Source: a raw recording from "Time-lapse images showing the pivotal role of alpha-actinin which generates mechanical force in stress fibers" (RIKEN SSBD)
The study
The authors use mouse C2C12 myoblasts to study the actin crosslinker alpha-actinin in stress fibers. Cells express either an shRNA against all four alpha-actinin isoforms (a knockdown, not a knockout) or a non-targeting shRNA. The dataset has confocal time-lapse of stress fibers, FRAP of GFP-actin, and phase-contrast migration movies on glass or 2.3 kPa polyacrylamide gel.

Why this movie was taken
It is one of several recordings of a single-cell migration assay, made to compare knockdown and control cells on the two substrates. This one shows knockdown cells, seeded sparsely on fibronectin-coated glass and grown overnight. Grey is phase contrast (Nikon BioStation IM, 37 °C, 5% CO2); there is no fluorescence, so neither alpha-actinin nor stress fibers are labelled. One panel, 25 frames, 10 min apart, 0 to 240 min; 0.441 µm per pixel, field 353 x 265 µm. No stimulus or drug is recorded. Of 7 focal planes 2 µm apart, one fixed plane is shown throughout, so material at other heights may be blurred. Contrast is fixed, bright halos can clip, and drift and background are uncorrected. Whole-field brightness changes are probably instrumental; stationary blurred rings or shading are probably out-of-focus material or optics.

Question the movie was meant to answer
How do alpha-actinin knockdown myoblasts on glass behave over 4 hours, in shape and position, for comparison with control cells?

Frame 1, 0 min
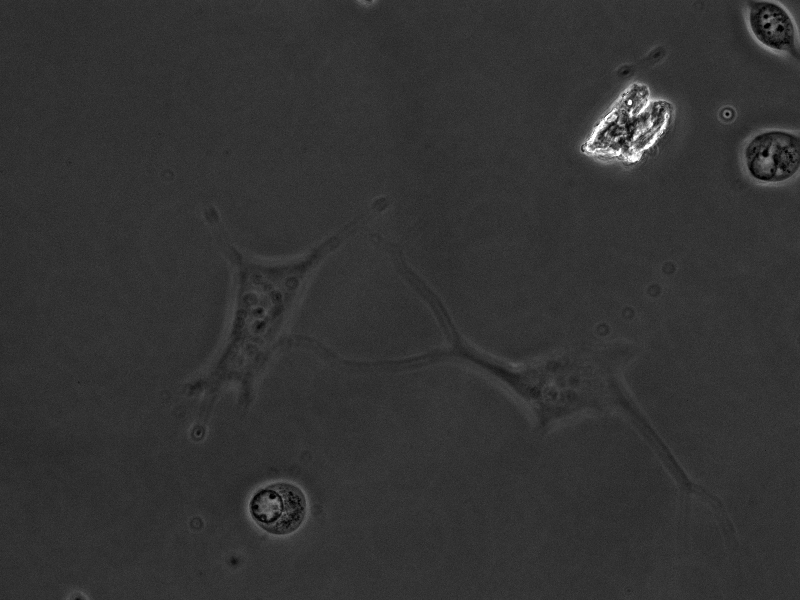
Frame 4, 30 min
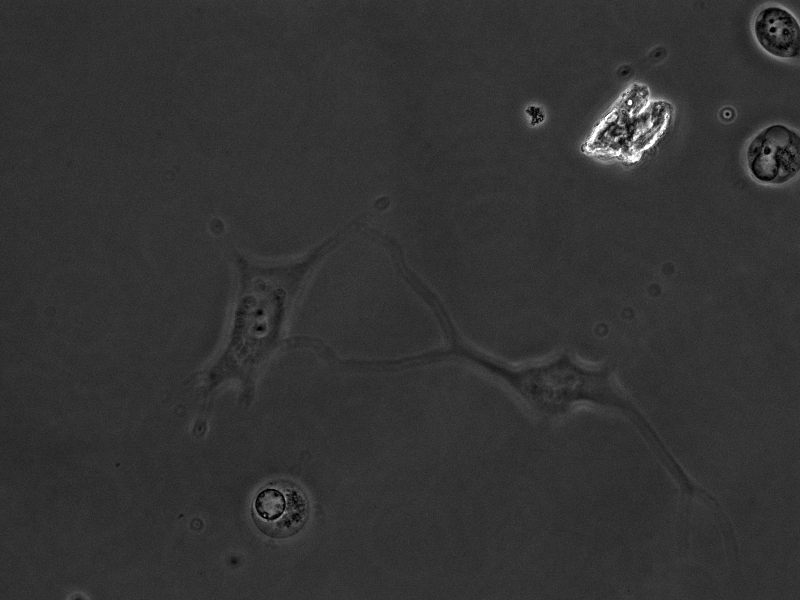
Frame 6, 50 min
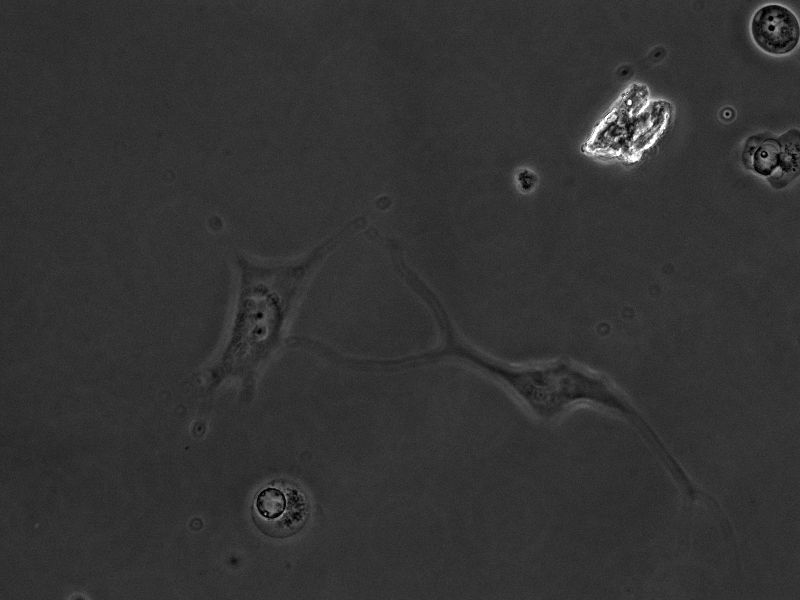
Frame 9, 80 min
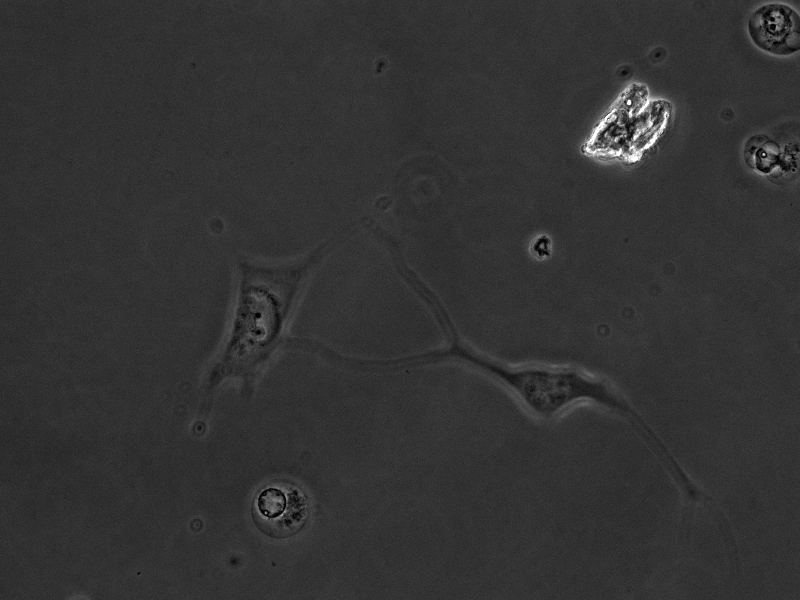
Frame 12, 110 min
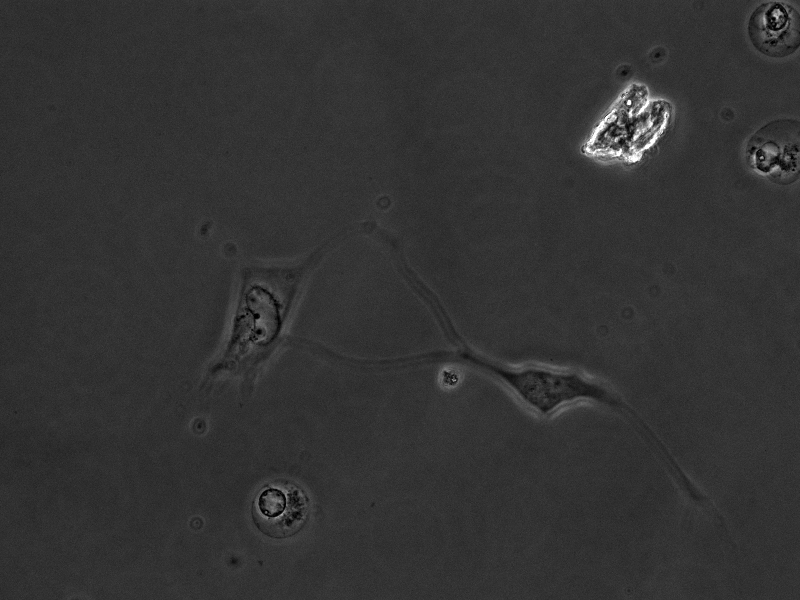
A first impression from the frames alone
Staggered collapse: poorly spread cells fail first, the left spread cell follows, and the right one begins rounding last. Seen: the isolated cell loses its halo by 20-30 min. The vacuolated edge cell lobes from 40 min and is smoothly ballooned by 90 min. The other edge cell widens and loses its halo from 70-100 min. The left spread cell rounds by 160 min, then loses its halo and swells by 190 min. The right spread cell rounds from 200 to 240 min but keeps its halo and moving granules. Known: halo loss with swelling and stillness fits lytic (oncotic or necrotic) injury. Inference: the order suggests a shared field stress (light, medium, culture age) to which well-spread cells resist longer, or loss of adhesion as the step that makes a cell vulnerable. The summary describes the sequence but not the order by spreading state. Few cells, and the right cell has not completed the sequence.

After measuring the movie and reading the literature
Cells round up, then fade, one by one
In this sparse field of muscle precursor cells, four of five cells turn pale and still at different times over four hours, as dying cells do, but the apparent rule that flatter cells last longer is not established, because rounding up is itself a step on the way to fading.

What could not be tested comes first: there is no permeability dye, no unimaged field and too few cells to relate spreading to survival. Membrane failure, death type and cause are therefore inferred.

Four of five knockdown myoblasts in this field end pale and still, at different times. The isolated round cell's bright rim falls from 33 to 18 in 20 min. The vacuolated edge cell lobes at 40 min and balloons by about 90-100 min. The upper edge cell, first tapered, becomes round and bright, then fades from 63 at 60 min to 12 at 120 min. The left cell is round by 160-170 min and faded by 190 min. The fifth, on the right, is still bright at 240 min. Background and debris are steady. The movie shows one of seven focal planes, so rim brightness may be biased, and the left nucleus may seem to sharpen partly through focus; this would not produce lobing, rounding or nuclear shrinkage.

The rule that spread cells resist longer is weak. In 3 of 3 cells that started non-round and lost their rim, a round, bright stage came first. Cells already round at the first frame may be further along, which makes the rule partly circular, although they may instead never have spread. The two spread cells had similar body areas, about 1,255 and 1,165 um2 by hand. The right one retracted first, to about 550 um2 by 60 min, yet outlasted the left. 'Right rounds last' holds only for the final shape.

The nucleus shrinks during and after rim loss in 2 of 2 cells measured, 129 to 78 and 315 to 192 um2. The nearest paper opened, PMC6294780, describes nuclear condensation at membrane rupture in macrophage pyroptosis; nothing beyond a C2C12 example is left as new.

Swelling is uneven: about 14% in the left cell, hardly any in the isolated cell. One of five other movies, a knockdown field, has a cell whose rim drops from 103 to 44 between 210 and 220 min beside a living neighbour, but without swelling or a clear shrinking nucleus. The multi-cell order repeats in none. Rim loss in 2 of 4 knockdown and 0 of 2 control fields is too little to implicate alpha-actinin. A shared stress in the main field remains plausible, since every cell there changes.

The source paper could not be found; the record and the review passages read do not mention death. The best account is ordinary lytic-type death on individual schedules. In a migration analysis such cells would look stationary (inference).

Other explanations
Several may act together, so these do not sum to 100%. 
1. Shared field stress (light, medium, local toxicity) setting off the deaths, about 50% as a contributor. For: 5 of 5 cells here change within 4 h, while 4 of 5 other movies show no death. Against: in Glass2_0203_2 one cell fades beside a living neighbour, though that is another field. Not testable without unimaged fields. 
2. Spreading itself protects, about 10%. For: the two spread cells are the last by rim loss, n = 5. Against: similar areas of those two, and the one that retracted first outlasted the other. 
3. Adhesion loss triggers death, about 15%. For: retraction precedes rim loss in 3 of 3. Against: the left nucleus shows a clear interior and dark rim by about 80 min, before rounding, which may partly be focus; the right cell stays bright for three hours after retracting. 
4. Knockdown effect, about 15%. Rim loss in 2 of 4 knockdown and 0 of 2 control fields opened; too few, and controls hold only one or two cells each. 
5. Fixed focal plane or optics producing the rim loss, under 3%; it can bias brightness, but not the lobing, rounding and nuclear shrinkage. 
6. Mitotic rounding: under 5% for the four faded cells; about 10% for the right cell.

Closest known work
Nearest: PMC6294780 (opened, passages), macrophage pyroptosis: swelling, then nuclear rounding and condensation at membrane rupture. Same: nuclear shrinkage with apparent membrane failure. Differs: defined trigger, macrophages, dyes. I do not claim pyroptosis. 
PMC6994697 (opened, passages): label-free phase imaging; lytic cells bleb, swell and rupture while staying adherent, another class rounds and loses contact, then blebs and ends in secondary necrosis. Our cells share features of both. Differs: prostate lines, drugs. 
PMC4614995 (opened, passages): necrotic swelling with larger adhesion area; here spread area falls first. 
PMC2978680 (not opened; abstract opening): alpha-actinin-4 and fibroblast spreading. 
Left as new: nothing beyond an uncontrolled example in C2C12 myoblasts.

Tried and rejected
Local-contrast segmentation took in halos and debris. A first ray measurement used wrong centres. Full-frame masks failed on faint spread cells. The first corrected ray fit followed the left nucleus and parts of the isolated and lower cells; from it only the top, right and Glass2_0203_2 values are used, and the last includes visible misfits in some frames. Outlines were refitted with overlays and hand polygons; the left outline at 150-160 min and the isolated outline in some frames still err. Left nuclear values before 170 min mix in granules and are not used. Not run or not possible: permeability dye, unimaged fields, spread area against rim-loss time across many fields (only six rim-change cases, five in one field), and rim measurement of the living cells in the other movies.

